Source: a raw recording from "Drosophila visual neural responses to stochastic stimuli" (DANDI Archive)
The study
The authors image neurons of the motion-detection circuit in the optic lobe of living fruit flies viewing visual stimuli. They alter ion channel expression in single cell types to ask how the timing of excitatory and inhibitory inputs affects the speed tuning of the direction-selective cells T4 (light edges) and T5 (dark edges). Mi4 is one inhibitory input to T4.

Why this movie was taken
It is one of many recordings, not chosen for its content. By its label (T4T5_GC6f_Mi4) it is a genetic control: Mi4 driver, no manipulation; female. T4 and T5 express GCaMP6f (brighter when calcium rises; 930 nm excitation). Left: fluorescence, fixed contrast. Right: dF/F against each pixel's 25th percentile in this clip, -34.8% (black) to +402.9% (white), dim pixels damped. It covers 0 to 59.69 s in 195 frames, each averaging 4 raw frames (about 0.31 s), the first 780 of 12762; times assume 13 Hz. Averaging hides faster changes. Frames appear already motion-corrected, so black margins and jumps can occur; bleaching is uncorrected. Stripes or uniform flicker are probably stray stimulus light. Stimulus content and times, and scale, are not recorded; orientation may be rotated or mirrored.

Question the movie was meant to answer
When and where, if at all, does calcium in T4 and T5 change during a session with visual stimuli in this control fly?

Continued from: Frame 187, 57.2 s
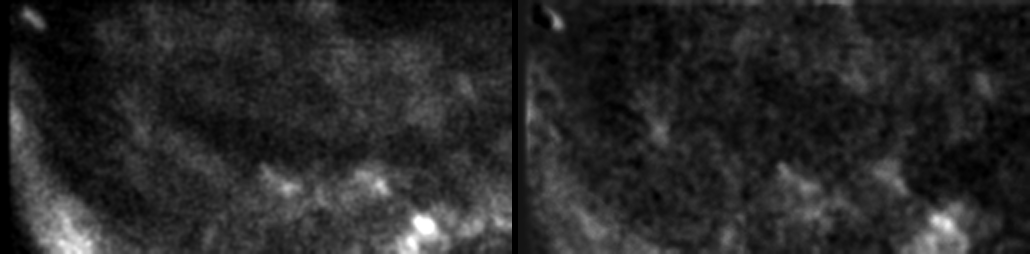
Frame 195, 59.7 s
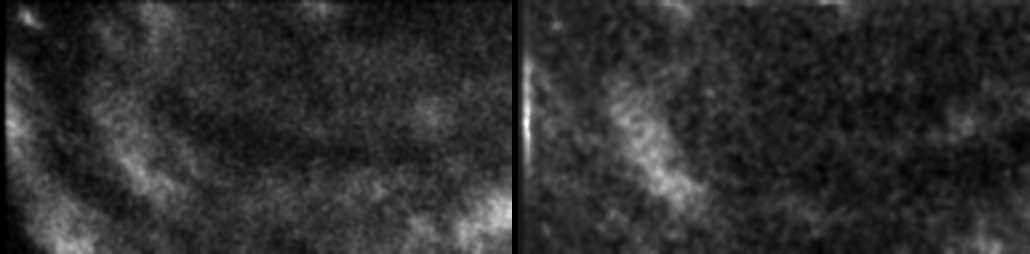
T4/T5 activity hands over from the lower band to the curved band on the opposite side of the tissue, repeating the sequence of 8.3 to 11.1 s. The lower-band and lower-margin groups stay active to about 58.2 s, when far-side processes across the dark gap have joined. GCaMP6f then falls in the lower groups from 58.5 s and more slowly on the far side, reaching near baseline by 59.4 to 59.7 s. A small elongated patch in the curved band holds its place throughout. Beside it, a new patch brightens at 59.4 s, and by 59.7 s a broad stretch reaching further toward the lower margin is active, with a small group at the upper margin.

Place by place and in the same order, this is the earlier response about 48.6 s later, including the start of the curved-band front. That makes a repeated stimulus, with the same edge re-entering the same retinotopic columns, much likelier than spontaneous activity. The response is reliable enough in this control fly that even the groups' layout recurs.

The clip ends mid-response, so the new front itself cannot be followed. The line at the outer edge indicates movement, and softer focus at 59.7 s may broaden the signal, but neighbouring tissue stays quiet.

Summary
T4 and T5 turn local luminance changes into direction-selective calcium signals. In T4, slow inhibition from Mi4, intact here, should help set which motion speeds drive the cell. After a small transient at 6.5 s, their processes produced four travelling fronts. Two ran along the curved band and lower margin, with a partner strip deep across the dark gap (10.8 to 12.9 s and 23.1 to 25.2 s). Two ran the opposite way, in strips hugging the gap on both sides (32.9 to 36.0 s and 46.5 to 48.3 s). Stationary groups and the outer band switched on abruptly around 8.0, 32.3 and 56.6 s, and other local groups stayed lit at 13 to 16.6 s and fired at 36.6 to 40.0 s. From 57 s the response repeated that of 8.3 to 11.1 s, about 48.6 s later, and was unfinished at the end. Local signals were near their minimum at 19.1 to 21.5, 28.0 to 31.7, 41.2 to 45.2 and 52.0 to 56.3 s. Returning responses show that the lulls were not lost responsiveness. A slow diffuse background, present even outside the labelled processes, was high in the first and third lulls and low in the others; it is probably stray light or out-of-focus fluorescence, not local calcium.

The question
Largely answered for when and where. Calcium in T4/T5 processes clearly changes, locally and in order. Compare the curved band at 11.1 s, the same band at 23.4 s, the paired patches beside the gap at 35.4 s and the upper margin at 48.3 s. The 48.6 s repeat argues strongly for stimulus drive. Another Mi4-driver control fly in this dataset has its main responses near 11, 23, 36 and 48 s too, with the same two directions, which supports a shared stimulus schedule. Drift and focus cannot produce these sequences, although detail sharpens about every third frame and exaggerates single-frame changes. The movie cannot show what the stimulus was, separate T4 from T5, assign layers or give speed tuning. A control alone says nothing about Mi4's contribution.

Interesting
1. Fronts running in opposite directions use different strips: outer ones for the first two, inner ones beside the gap for the next two, and a second control fly shows the same split. Probably these are layers holding subtypes with opposite tuning, as known in the lobula plate (PMC5582866). Sure of the pattern, moderately sure of the cause. Test: a layer marker and direction mapping.

2. Each direction appears once while the diffuse background rises and once while it falls, about 12 s apart. A light edge followed by a dark edge in the same direction would give this, with T4 and then T5 leading. Sure of the timing, unsure of the contrast. Test: stimulus records, and T4-only and T5-only drivers.

3. Some processes stay active for seconds after a front has passed: the end of the first front until 16.6 s, and a strip across the gap until 40.0 s. Lasting drive or slow calcium clearance could explain this. Fairly sure it happens. Test: stop an edge over those columns, and use a faster indicator or voltage imaging.

